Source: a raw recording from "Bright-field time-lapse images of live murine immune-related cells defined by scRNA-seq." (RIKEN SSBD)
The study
The depositors filmed single live mouse cells in bright field, then isolated each with an automated cell picker and assigned its type by single-cell RNA sequencing. One set covers three cell lines (T cell, leukemia, hematopoietic progenitor); the other covers primary peripheral blood mononuclear cells (CD4+ T, CD8+ T and B cells).

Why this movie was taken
It is one of many single-cell recordings, not chosen for any event, and may be uneventful. The central cell was typed as a primary CD4+ T cell after filming. Greyscale transmitted light, Nikon Ti2-E inverted microscope, 20x objective, one focal plane, one panel. There is no fluorescent marker; brightness is optical contrast and depends on focus. 30 frames, 1 min apart, 0 to 29 min. The field is 32 x 32 µm, enlarged 4x (bicubic) from 100 x 100 pixels to 0.08 µm per pixel, so fine detail is limited. Contrast is fixed; no frames were dropped or averaged. The crop appears re-centred on the cell in each frame (inferred), so travel across the dish cannot be read. No treatment, stimulus or control is recorded; medium, temperature and substrate are unknown.

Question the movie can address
What do the cell's shape, outline and internal contrast look like over 29 min, and do they change?

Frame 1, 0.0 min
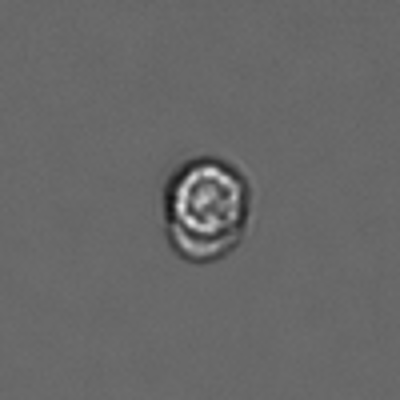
This is a single mouse CD4+ T cell from blood, a helper lymphocyte that, when resting, is little more than a nucleus packed with condensed chromatin inside a thin shell of cytoplasm. Beneath its membrane lies an actin–myosin cortex. In other work, cortical tension keeps such cells round in suspension, while local actin polymerisation, or local release of the membrane from the cortex, lets them push out protrusions to crawl and probe other cells. No stimulus is recorded, so the movie simply asks how steady this cell's shape and interior are over half an hour, before sequencing gives its identity.

The outline is already two-part rather than spherical. A compact, strongly refracting body, about 6–7 µm wide, carries a smooth cap on one side that brings the whole to nearly 9 µm. The mottled interior of the body probably reflects mostly nucleus and crowded organelles, though focus also shapes this pattern. The cap is paler and featureless, and its outer edge curves about as broadly as the body itself. A second round cell of similar size, largely overlapped by the first, would give this outline; a stray red cell, about 5.5 µm across in mouse (PMC10891711), or another leukocyte would fit. The cap could instead be the T cell's own organelle-poor cytoplasm, as a blunt actin-driven pseudopod or an unusually broad bleb. Whether it slides across the body, retracts or keeps swelling should help separate these.

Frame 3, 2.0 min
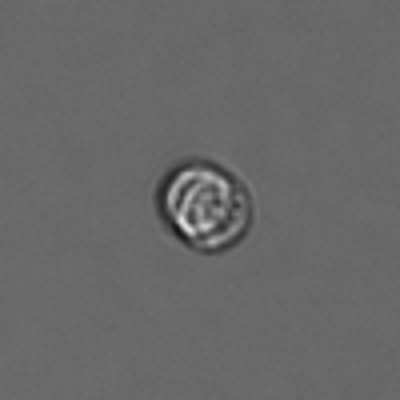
The two-part arrangement shifts within a minute. The cap holds its place for the first minute, with a notch sharpening where it meets the body. By 2 min the single cap is gone as such: a crescent lies along one flank and a second on the opposite side, with the mottled core between them. The whole has shortened from roughly 9 by 7 µm to about 8.5 by 7 µm, and its projected area falls only slightly.

Two round cells of similar size, now overlapping more completely, would look just like this: each rim shows beyond the other on its own side, and the core is where they overlap. The two outlines fit arcs of nearly equal size whose centres have closed from nearly 2 µm to about 1 µm apart. This explains the opposite crescents more simply than cytoplasm being redistributed around the T cell's nucleus. A single two-lobed T cell rolling, or a bleb shifting around its surface, cannot be excluded at one frame per minute, but a bleb would have to be about as broad as the cell.

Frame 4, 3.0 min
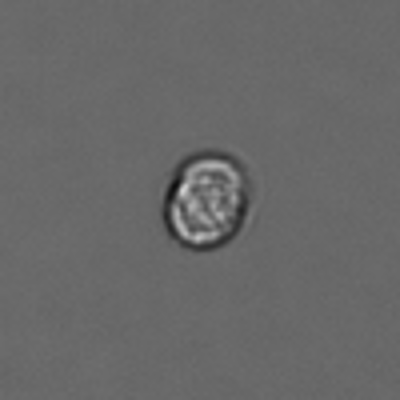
The pair returns to a single-capped outline within a minute. A smooth, pale lobe now occupies one pole, marked off from the mottled body by shallow shoulders on both sides. The whole is about 8.5 by 7 µm, with projected area almost unchanged from 2 min, so nothing suggests swelling.

The lobe now lies on nearly the opposite side of the body from the cap at 0–1 min. Its edge again curves as broadly as the body, and the two centres have moved apart again, to about 1.6 µm. A second round cell that slid across the T cell, above or below it, would follow this course without either cell changing shape. A T cell with a persistent lobe tumbling end over end would look similar, while a bleb travelling around the cortex fits less easily because the lobe is so broad. The interior pattern has changed too much to follow as a landmark.

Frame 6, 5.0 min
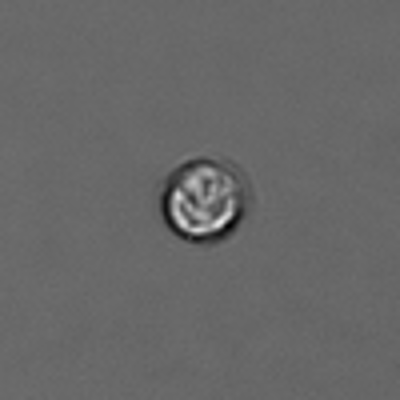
The T cell's outline becomes nearly circular over these two minutes. Its length falls from about 8.5 to just over 7 µm while its width hardly changes. At 4 min the lobe is still present but projects less, and its rim has faded to a broad, dim edge. By 5 min no lobe projects, and V-shaped contrast fills the part of the cell where it had been. A smooth arc remains along the opposite side.

The projected area falls by roughly a sixth while the body does not widen, as might be expected if a large lobe of cytoplasm had been pulled back in by cortical actomyosin. A second round cell moving further behind or above the T cell fits better: its dim edge at 4 min still follows an arc about as broad as the body, and the fading suits an object leaving the focal plane. A single cell tipping its own lobe end-on would look similar, and some retraction or volume loss remains possible.

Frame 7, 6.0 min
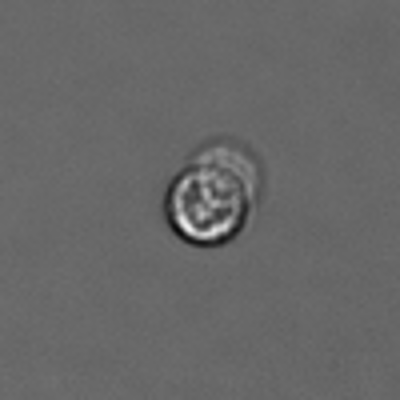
A second outline emerges beside the T cell within a minute. A broad, faint lobe, as wide as the body, now reaches about 2 µm beyond one side, while the compact body stays round and just under 7 µm across. The body's rim continues across the lobe's base, so the lobe lies partly above or below the body.

The lobe's edge follows a circle of nearly the same diameter as the body, with its centre about 2.4 µm away. Two complete, equal-sized round outlines, one sharp and one blurred, are best explained by another blood cell overlapping the T cell from a different height. This also explains how so large a lobe appears without any shrinkage of the body. The overlying cell's type cannot be read here. Alternatives remain: a thin actin-driven lamella would be pale too, and other T cells of this dataset extend faint, smaller lobes for about a minute; a bleb can also inflate within tens of seconds (PMC9337749), though rarely as a second sphere as wide as the cell.

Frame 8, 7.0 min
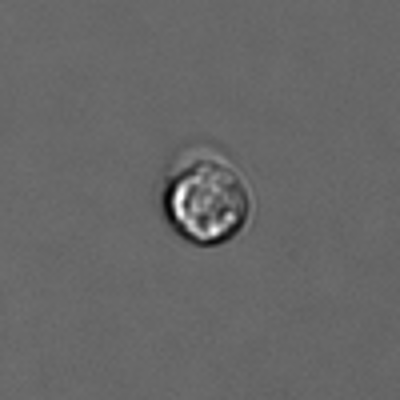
The faint lobe slides around the T cell and shows less of itself. It now sits roughly a tenth of a turn further round and projects only about 1 µm, as a smooth, pale, still blurred crescent. An out-of-focus neighbour moving behind or above the T cell would shift in this way; partial retraction of a thin lamella or bleb would also shorten it.

The body stays just under 7 µm wide but looks less circular, with flatter flanks, a blunt corner opposite the lobe and a small shoulder at one side of its base. These are probably slight deformations of the T cell's own cortex, perhaps where the two cells press together. The brightest part of the rim shifts in the opposite sense to the lobe, so the two do not turn together as a rigid whole in the plane. A compact bright spot near the body's edge could be an organelle or vesicle brought into focus, and the rest of the interior again cannot be tracked.

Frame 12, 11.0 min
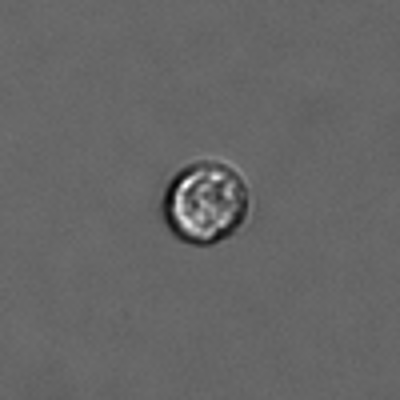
The T cell is left without a lobe within a minute and then stays nearly round, about 7 µm across, through 11 min, its longest spell so far without one. Cortical tension probably holds the whole surface in; a slight corner at one flank at 9 min is its only brief departure.

The body keeps the size it had while the lobe was beside it. A thick lobe pulled back into the cell should have widened it by roughly a tenth, so its contents probably never joined the T cell. This supports a separate cell that slipped out of focus or out of the field, although none is visible elsewhere in the frame. A thin lamella could have retracted with little effect on width, and a lobe hidden above or below the body remains possible.

The interior does not settle. Its mottling changes every minute, and at 10 min a V-shaped contrast opens toward the side where the lobe last lay, opposite a smooth arc, much as at 5 min. By 11 min that pattern has broken up. A surface fold, an indented nucleus or something overlapping could produce the V; rolling, internal rearrangement or small focus changes could explain the turnover. Nothing suggests progressive swelling or collapse.

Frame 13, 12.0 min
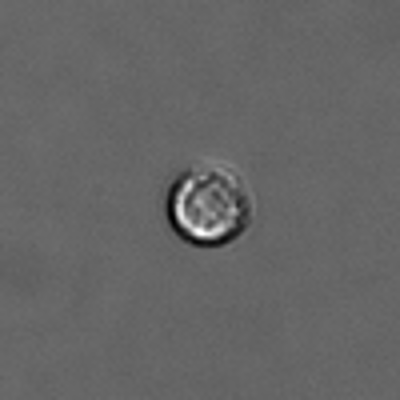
The T cell breaks its nearly round spell: over roughly a quarter of its perimeter, the strong rim gives way to a pale, thin-edged crescent about 1 µm deep. The rim ends abruptly at one shoulder and more raggedly at the other, beside a small bright spot, while a dark, uneven boundary separates the crescent from the mottled core.

The whole outline stays about 7 µm across, so the crescent has hardly extended beyond the former edge. Cytoplasm probably occupies this margin while the denser interior sits nearer the opposite side, where the rim remains smooth and strong. A shallow bleb forming where the membrane has left the cortex could do this, as could a thin actin-driven fold, or the cell tilting slightly. However, this flank has had the weaker rim, with a thin bright fringe outside it, since 8 min, and another T cell on this plate shows the same bias, so uneven illumination probably exaggerates the opening. Seeing the crescent sharpen and stay would favour a local protrusion.

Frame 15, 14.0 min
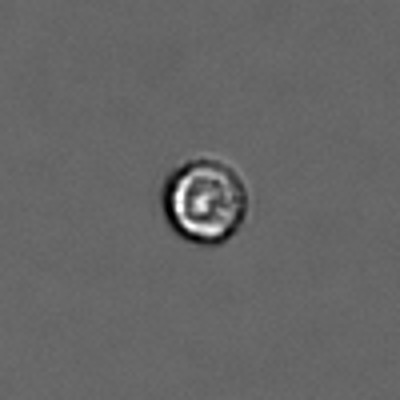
The T cell closes its margin again within a minute. At 13 min a continuous rim runs over the stretch where the pale crescent lay, though it is still weaker there, and by 14 min it has strengthened further. The crescent therefore neither stayed nor sharpened, which argues against a sustained local protrusion. A small, short-lived bleb remains plausible: in other cells, actin and myosin reassemble under the detached membrane and pull it back over a minute or two. The cell tipping the crescent out of view would look the same. The outline holds at about 7 µm, so there is still no sign of progressive swelling or shrinkage.

The interior changes more than the surface. Fine mottling at 13 min gives way to a bright central patch within a dark, incomplete ring, open toward one flank. This could be an indented nucleus, a surface fold or a lobe seen end-on, but a slight focus shift could also produce it. A faint blunt corner and flatter flank suggest the cortex is not evenly tensed, though only slightly.

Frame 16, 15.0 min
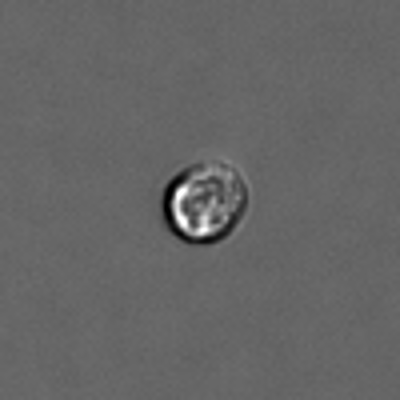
The T cell elongates slightly within a minute, to about 7.5 by 6.5 µm, and its rim gives way to a pale margin over roughly a quarter to a third of the perimeter. The flanks flatten and the mottled core sits away from the margin, so cytoplasm may have shifted a little toward one pole. The margin opens on the side where the rim was already weakest at 14 min, which is also the side the illumination dims, so the change of shape is better evidence for polarity than the weak rim itself.

The margin contains fine bright specks. They could be small vesicles, or ruffles from actin assembling beneath the membrane, either of which fits a freshly inflated, organelle-poor bleb less well, but they lie near the limit of resolution. Tilting of the cell remains possible, since the bright centre and dark ring have also broken into a curved dark band facing the margin. The outline's narrowing as it lengthens gives no sign of overall swelling.

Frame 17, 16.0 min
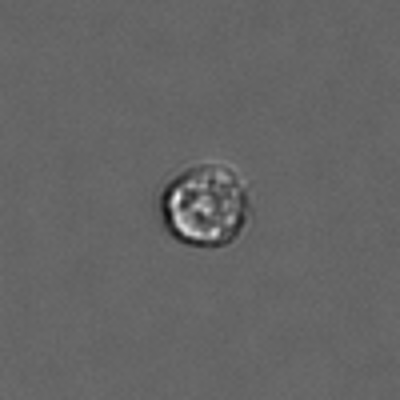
The T cell rounds up without closing its pale margin: the outline returns from about 7.5 by 6.5 µm to roughly 7 µm across, with little change in projected area. The thin-edged margin still covers about a third of the perimeter, and bright specks still line part of it. The margin has outlasted the crescent of 12 min, so a lasting patch of speckled cytoplasm is possible, but it lies on the dimly lit side and the rim weakens on the strong side too, so a change in tilt or focus may explain much of it.

The cortex is probably unevenly tensed, because the opposite flank forms a blunt corner. A tiny bright nub also sits at the margin's outer edge; it could be a small membrane protrusion or a vesicle, but it is near the resolution limit.

The interior again shows a bright central patch among dark spots, resembling 14 min, a rearrangement that the same tilt or focus shift could produce.

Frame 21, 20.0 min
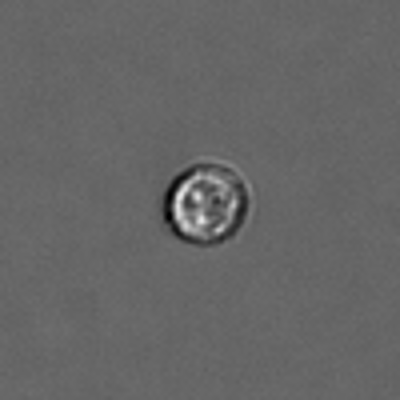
The T cell keeps its pale margin for several minutes and then closes it, becoming almost circular, about 7 µm across, with little change in projected area. The opening narrows at 17 min, loosens again into a weak, speckled margin at 18 and 19 min, and only at 20 min gives way to a nearly continuous rim. The cortex may have drawn the surface back to even tension, but the rim strengthens on both sides at 20 min, so a return toward focus could contribute.

The margin keeps to one side for about five minutes, but that is the side illumination weakens, so its constancy says little about whether the cell is turning.

The interior keeps changing, and by 20 min a bright ring almost encircles a core with a few bright and dark spots. Those may be condensed chromatin or organelles, but the more even ring may partly reflect focus. A tiny dark bump on the flank roughly opposite the former margin could be a membrane fold or attached particle. The cell shows no sign of progressive swelling or collapse.

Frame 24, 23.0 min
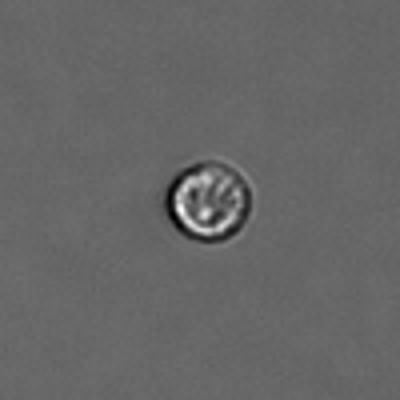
The T cell briefly loosens its margin again and then rounds up. At 21 min the rim gives way to a pale, speckled margin over roughly a quarter of the perimeter. By 22 min that side has a rim again, still weak and uneven, and by 23 min the rim is nearly continuous, with the outline holding at about 7 µm. Local weakening and recovery of the cortex, with a small bleb or ruffle, could explain this, but the opposite rim also dims at 21 min and recovers with it, as a small change in height or focus would cause.

The opening recurs on about the same side as the margin of 15–19 min. This side also has the weaker rim when the cell is round, and another T cell on this plate is weaker on the same side, so the recurrence is probably largely optical and is not good evidence for a lasting pole or against rolling.

The interior changes from dark streaks through a bright centre to streaks fanning toward that side. These may be surface folds or nuclear indentations, or a focus shift. The dark bump of 20 min is gone by 21 min, so it was transient or moved out of view.

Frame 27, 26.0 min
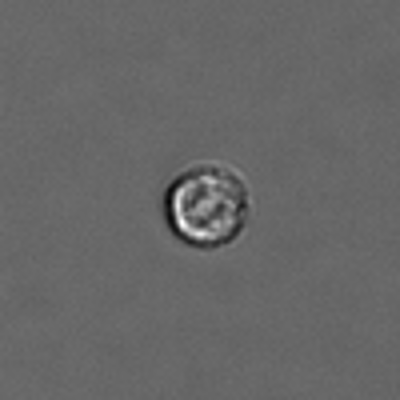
The T cell opens its margin again, closes it, and starts to loosen it once more, so its appearance keeps fluctuating rather than settling. At 24 min the strong rim gives way to a pale, speckled margin over about a third of the perimeter, ending abruptly at a shoulder with a small dark bump. By 25 min the rim is nearly continuous and the bump has gone. By 26 min it is weak and broken on that side again, though less openly.

At 24 min the opposite rim stays as strong as before, so simple defocus does not explain this opening; a shallow bleb, a ruffle or a local weakening of the cortex is more plausible here, with slight rocking as the alternative. The choice of side probably owes much to uneven illumination, so it does not by itself show a lasting asymmetry. The bump could be a membrane fold pinched at the margin's edge.

The interior still rearranges every minute, ending with a pale band between dark patches, possibly nuclear lobes or folds, or a focus effect. The outline stays about 7 µm across, so these fluctuations bring no obvious swelling, shrinkage or lasting polarity.

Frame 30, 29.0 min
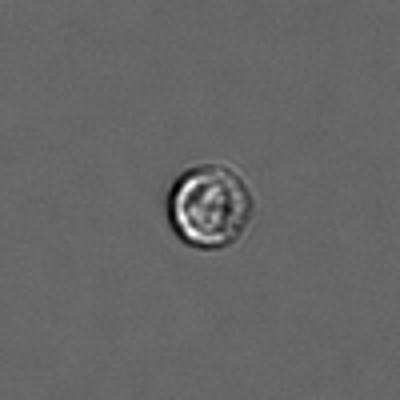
The T cell ends still restless, one side of its margin loosening and re-forming without the cell polarising. At 27 min that side opens over about a third of the perimeter, thin-edged and speckled. By 28 min a weak rim is returning beside a flattened flank, and by 29 min it is nearly continuous, drawn into a blunt corner. A dark curved boundary now separates the core from a pale crescent about 1 µm deep, so organelle-poor cytoplasm or a shallow fold probably lies there.

Uneven cortical tension could produce the flat flank and corner. However, at 27 min the opposite rim also dims and the interior turns finely mottled, so a change in cell height or focus probably exaggerates the opening, on the side already dimmed by illumination.

The large lobe of the first 7 min never returned, as expected if it was a second cell that left. With the outline still about 7 µm across, as it has been since 8 min, the T cell shows no division, spreading, blebbing collapse or progressive swelling. It remains compact with small surface changes; whether these are normal activity, handling stress or rocking cannot be settled here.

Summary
A resting CD4+ T cell is mostly nucleus in a thin shell of cytoplasm. In other work, its shape reflects cortical actomyosin tension set against internal pressure and actin-driven protrusion.

The movie opens with a two-part outline nearly 9 µm long: a mottled body and a smooth, pale cap (0–1 min). Two opposite crescents follow at 2 min, then a lobe on nearly the opposite side that fades (3–4 min), a nearly round outline (5 min) and a faint, blurred lobe (6–7 min). In most of these frames the lobe's edge fits a circle as wide as the body, and at 6 min two equal round outlines overlap. A second blood cell sliding over or under the T cell probably explains this better than a bleb. One T cell rolling with a persistent lobe, or a brief thin lamella, remains possible.

From 8 min the T cell is alone in view and stays about 7 µm across, elongating slightly at 15 min. One side repeatedly loses and regains its strong rim, most openly at 12, 15–16, 18–19, 21, 24 and 27 min. Small cortical changes may contribute, but that side is dimmed by illumination and focus varies. The interior pattern changes nearly every minute. The cell did not divide, spread or progressively swell.

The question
The outline and internal contrast do change, but much of the early change is probably not the T cell's own. The outline goes from elongated and capped (0 min), through faintly lobed (6 min), to compact and nearly round (8–29 min), while the body itself keeps about the same diameter throughout. Its rim opens on one side at 12 min and is nearly closed at 20 min. At 29 min a pale crescent lies inside a weak rim with a blunt corner.

The mottling also rearranges, but one focal plane and 1-min intervals cannot separate internal movement from rolling or focus change. The frames therefore do not establish mechanism, cell volume, travel or activation state.

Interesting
1. The lobe of the first 7 min is about as wide as the T cell, crosses from one side of it to the other, fades and does not return. It is probably a second cell, perhaps a red cell or another leukocyte, although none is seen leaving. Confidence is moderate. The uncropped field, a focus series or a membrane dye would settle it, and would show whether the cells merely overlapped or touched.

2. The rim repeatedly opens on the same side after 12 min. Another T cell on the same plate has its weaker rim on that side too, whereas an evenly lit B cell from another plate does not. Confidence is moderate that the side is largely optical, and low that it marks a weak cortex or uropod-like pole. The opening at 24 min, when the opposite rim stays strong, is the best candidate for real surface activity. Rotating the sample and labelling F-actin and ezrin would test this.

3. Projected area at the end is roughly a fifth below that at 0 min, but almost all of the fall comes with the loss of the lobe, and area is flat from 8 min on. The T cell itself therefore probably did not shrink. Confidence is moderate, since tilt affects area. Volume measurement by fluorescence exclusion would test this.

